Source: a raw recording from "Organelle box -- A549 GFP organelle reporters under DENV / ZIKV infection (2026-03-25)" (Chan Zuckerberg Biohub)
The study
Live A549 human lung adenocarcinoma cells, each well carrying one GFP-tagged organelle marker, were imaged in 3D every 6 h on a spinning-disk confocal in two uninfected wells, one Dengue-infected well and one Zika-infected well. The collection records organelle markers over time with and without virus.

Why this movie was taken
It is one field of an uninfected control well (A1), one of 18 control fields with this marker, and was not chosen for what it shows. Left panel: GFP-tagged NPM1, a nucleolus marker, as the archive's maximum projection, which may not span the cells' whole depth. Right panel: meant for label-free phase, but that channel was not recorded in any of the four frames, so it is blank. Frames are at 0, 6, 12 and 18 h after the first; filming began a few hours after virus was added to the infected wells. 0.353 µm per pixel; no clock or scale bar. Fluorescence is reduced in size, gamma 0.7, with fixed contrast; the brightest parts can saturate. Bleaching, drift and focus are uncorrected. Cells can move, divide or detach unseen between frames.

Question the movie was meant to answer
In uninfected cells, how is the NPM1 signal distributed, and do it, the cells' shape or their number change over 18 h?

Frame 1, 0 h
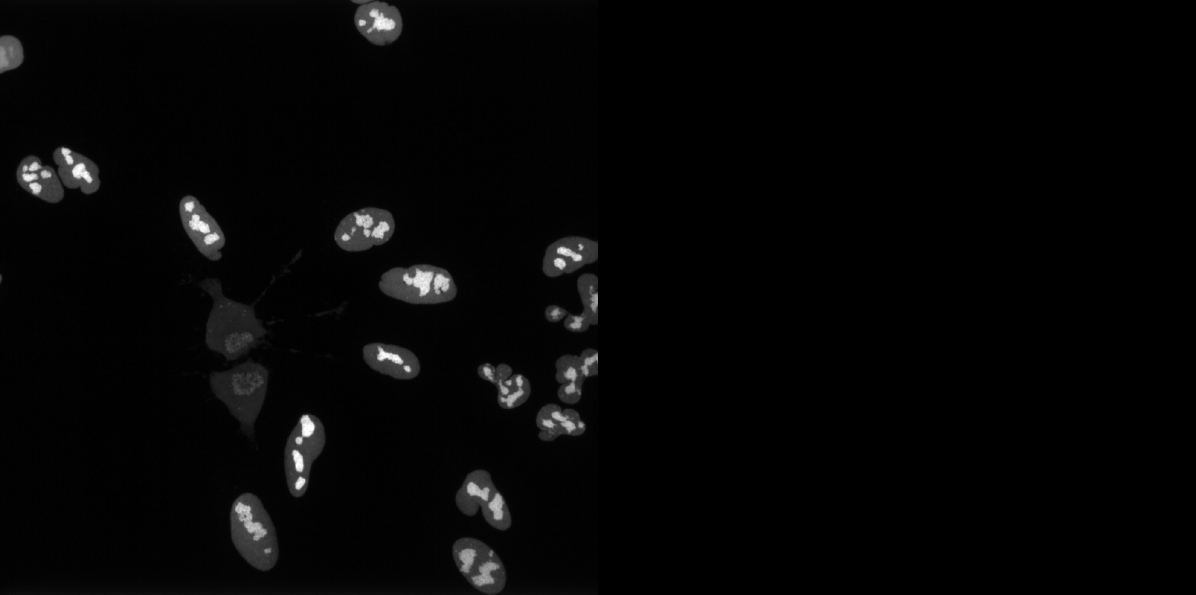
These A549 cells are ordinary interphase cells for the most part, with their ribosome factories assembled. NPM1 (nucleophosmin) is an abundant protein of the granular component, the outer nucleolar layer where ribosomal subunits mature. It is known to form oligomers that bind rRNA and arginine-rich proteins, building a liquid-like condensate [PMC5827731] that exchanges with a nucleoplasmic pool. Both pools show here: most of about 19 nuclei hold several intense, irregular nucleoli in a dimmer nucleoplasm, with almost no cytoplasmic signal. Dark pores in some nucleoli are probably NPM1-poor fibrillar centres and their surrounding dense fibrillar component, where rRNA is made and first processed. One nucleus at the left edge partitions NPM1 weakly, with paler nucleoli and brighter nucleoplasm.

Two neighbouring cells differ: NPM1 fills their cytoplasm, with a few specks, and a grainy patch of about 50-80 µm² stands where a nucleus of roughly 200 µm² would be expected. They are probably sisters leaving mitosis, with NPM1 still coating compact chromosome masses, as it is known to do in division [PMC4032110]; thin beaded processes around them may be retraction fibres left from mitotic rounding. NPM1 then returns through prenucleolar bodies, and the cytoplasmic specks fit nucleolus-derived foci [PMC3347620]. Stress or weak expression is possible; recovery of compact nucleoli by 6 h would favour mitotic exit.

Several nuclei are deeply lobed, and one at the right edge carries a small lobe on a thin neck, so without virus this population already includes misshapen nuclei, perhaps from faulty divisions. With phase missing, most cell outlines are invisible.

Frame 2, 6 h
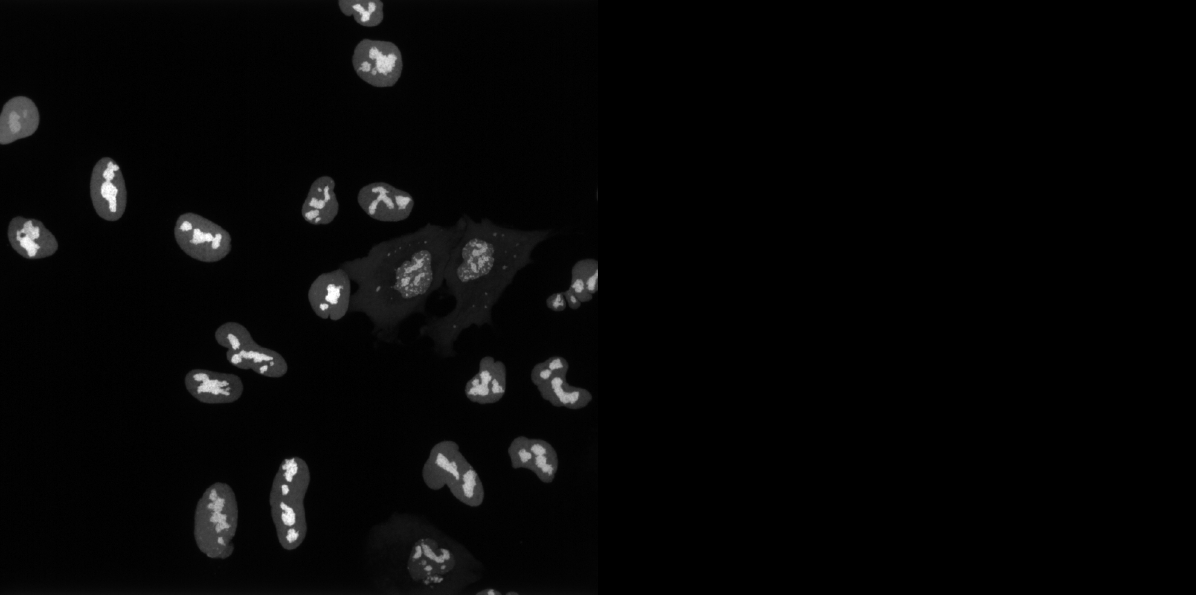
NPM1 looks as if it is being re-imported and rebuilt into nucleoli in newly divided cells, while the interphase cells keep their factories. Two adjoining, spread cells have partly formed nucleoli amid fine nucleoplasmic grains, with a diffuse cytoplasmic pool and scattered cytoplasmic specks. Their nucleoli are only about 2.5 times brighter than their nucleoplasm, against about 4-6 times in most interphase nuclei, so partitioning is incomplete. The grains fit prenucleolar bodies, which carry NPM1 and processing factors back to sites of resumed rRNA synthesis; the specks fit nucleolus-derived foci, where NPM1 is known to persist into G1 [PMC3347620]. A third cell, near the bottom, has larger nucleolar pieces but still some cytoplasmic NPM1 and a cluster of grains beside its nucleus, so it is probably further along.

The earlier dispersed pair most likely recovered: two nuclei with compact nucleoli now lie near its former position, which supports mitotic exit. The new pair probably came from another division nearby. A candidate mother is the largest nucleus at 0 h, about 280 µm², which lay almost between the two cells' present positions and is no longer recognisable there. The alternative, that the first pair moved about 80 µm and reassembled unusually slowly, cannot be excluded across a 6 h gap.

About 22 nuclei are now present, against 19; division probably contributes, although cells also cross the edges. Lobed nuclei persist with intact nucleoli.

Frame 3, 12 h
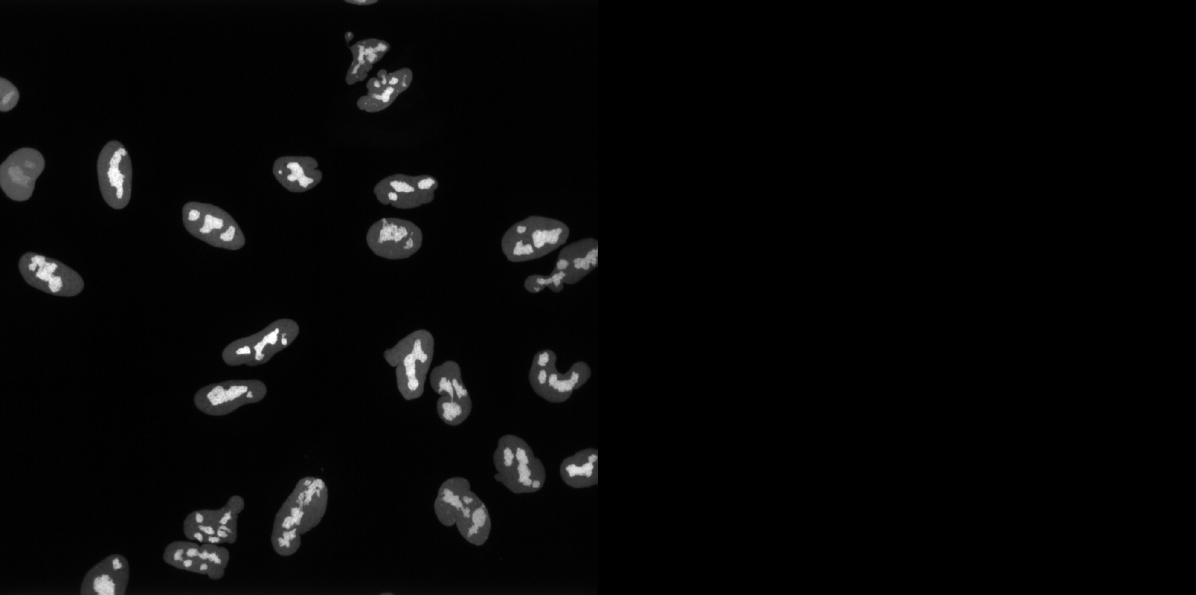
Almost every nucleus in view now holds assembled nucleoli, and the strong cytoplasmic NPM1 seen at 6 h is gone. Compact-nucleolus nuclei flank the spread pair's former site, which favours completed mitotic exit over lasting stress, though identities are uncertain; the third 6 h cell cannot be followed and may have left across the bottom edge. One nucleus near the former site has a lacy nucleolus, whose stage one frame cannot tell.

At least two more divisions probably finished unseen. The nucleus near the top and the large one at lower left have each given way to two close, irregular nuclei. Around the top pair a very faint cytoplasmic NPM1 pool outlines a broad spread area, and fine grains remain in the nucleoplasm. Nucleoli are therefore back before the last cytoplasmic NPM1 has cleared, as expected late in mitotic exit, and this supports a recent division there. Multiple small nucleoli in the lower pair fit early G1, when several rDNA clusters nucleate separate condensates that can later fuse; migration could also bring neighbours together. A small NPM1-positive body joined to one of the top nuclei by a thin thread may be a nuclear bud or micronucleus, hinting at imperfect segregation.

About 25 nuclei are now present, including edge fragments, against 22. Lobed nuclei persist, and in one a thin NPM1 strand joins nucleoli through its narrowed middle, suggesting stretching or incomplete fusion.

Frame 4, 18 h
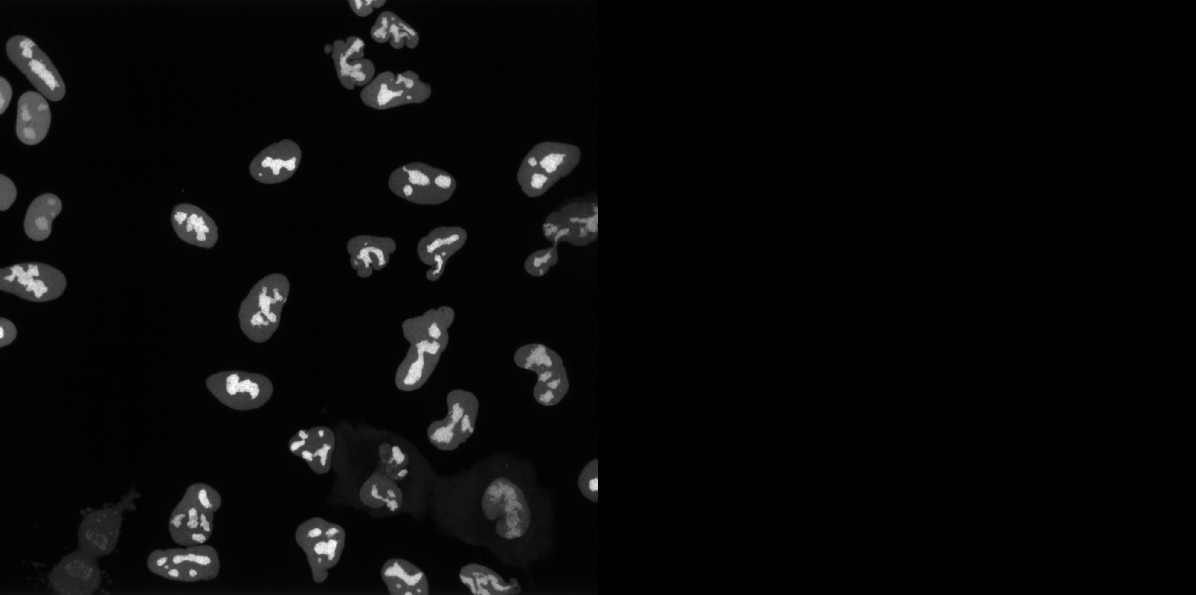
These uninfected cells keep dividing, and NPM1 is again between dispersal and reassembly. At lower left, two rounded cells still share a broad neck and carry surface blebs, so they are probably in late cytokinesis. NPM1 fills their cytoplasm, forms peripheral specks, and outlines threads and small rings in each compact chromosome mass, fitting a coat on chromosomes that have not yet rebuilt a nucleus. They lie near the large nucleus that was at the bottom edge at 12 h, a possible mother. Two spread neighbours keep a cytoplasmic pool with nucleoli already formed, fitting later mitotic exit, and lie on either side of the site where a large, bilobed nucleus with pale nucleoli was seen at 12 h. They are not alike, however: one has a broad pale nucleolus, the other bright compact nucleoli in a fragmented nucleus with grains between its pieces, perhaps from faulty segregation or a broken envelope.

Elsewhere, the lacy nucleus near the centre appears replaced by two lobed ones, so its lacy state may have preceded mitosis. Faint-NPM1 nuclei at left rise from two to about four, by division or entry. About 34 nuclei are present against 25, but about ten are cut by an edge against six, so entry contributes.

At the right edge, a lobed nucleus again has a thin tether and its cytoplasm now holds NPM1. It already had a thin neck at 0 and 6 h without such a pool, so envelope rupture is a plausible alternative to mitosis. The micronucleus-like body near the top persists. Over 18 h, nucleoli stay assembled in most cells; dispersal is confined to a few.

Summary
NPM1 condenses with rRNA and proteins into the nucleolar granular component, where ribosomal subunits mature, and exchanges with a nucleoplasmic pool. In most of these uninfected cells the condensates were present in every frame. At 0 h two adjoining cells had lost compact nucleoli and held NPM1 in the cytoplasm, with a small grainy patch of NPM1 in place of a nucleus. By 6 h two nuclei with compact nucleoli lay near that site, while another spread pair and a third cell combined partly formed nucleoli with cytoplasmic NPM1. At 12 h strong cytoplasmic NPM1 was absent, but a new pair of nuclei near the top still had a very faint cytoplasmic pool. At 18 h a dispersed pair reappeared, still joined by a broad neck and with NPM1 outlining chromosome-like threads; two spread cells kept a cytoplasmic pool, and a tethered lobed nucleus had NPM1 around it. Paired cells, the neck, apparent recovery and rising nuclear number favour mitotic exit, in which nucleoli are rebuilt in daughters. No metaphase or anaphase was caught in this field, and no cell could be followed through the sequence, so this remains an inference; another control field does show metaphase-like cells with NPM1 throughout the cytoplasm. Lobed nuclei were present throughout.

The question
Partly answered. NPM1 is concentrated in nucleoli, with a weaker nucleoplasmic pool, and this pattern persists in most cells in all four frames. Cytoplasmic NPM1 is clear in a minority at 0, 6 and 18 h, and only very faint, around one pair, at 12 h. Nuclear counts rise from about 19 to 22, 25 and 34, including edge fragments. Division probably contributes, but migration and drift across the edges prevent a growth rate from being measured. Nuclear shape varies without an obvious overall trend. Cell shape is unanswered for most cells because phase is missing; only NPM1-dispersed cells reveal their outlines, narrow or polygonal at 0 h, broadly spread in the 6 h pair, and rounded with blebs or broadly spread at 18 h.

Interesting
1. At the left edge, nuclei with weakly contrasted nucleoli and relatively bright nucleoplasm increase from one at 0 and 6 h to two at 12 h and about four at 18 h. Where nucleoli are visible, they are about 1.6-1.8 times brighter than the nucleoplasm, against 4-5 times in a typical nucleus here. Similar nuclei occur in other uninfected fields, including another well, so this is a recurring subpopulation. It may inherit altered NPM1 partitioning, from a tag defect, changed expression or low rRNA synthesis; local division and entry across the edge could both raise the count. The phenotype is clear, the lineage uncertain. Frequent tracking, tag sequencing and EU labelling of nascent RNA would test it.

2. At the right edge, what is probably one lobed nucleus has a thin neck at 0 and 6 h, a broader one at 12 h and a thin tether at 18 h, when NPM1 first appears in its cytoplasm. The envelope may have ruptured at the neck, or the cell may have just divided. High curvature is known to dilute lamin B in A549 nuclei and to favour rupture [PMC8928808], and in another uninfected well a tethered nucleus also gained faint cytoplasmic NPM1 between frames. A neck alone did not cause visible leakage earlier. Confidence is low. An NLS reporter, a cGAS or BAF rupture marker and a chromatin marker, filmed every few minutes, would separate these.

3. Spread cells at 6 and 18 h, and faintly the top pair at 12 h, keep cytoplasmic NPM1 although nucleoli have formed. Nuclear import may lag behind nucleolar assembly after mitosis, or stress or a leaky envelope may release NPM1. Confidence is moderate for mitotic exit. Cell-cycle reporters and import assays would distinguish them.

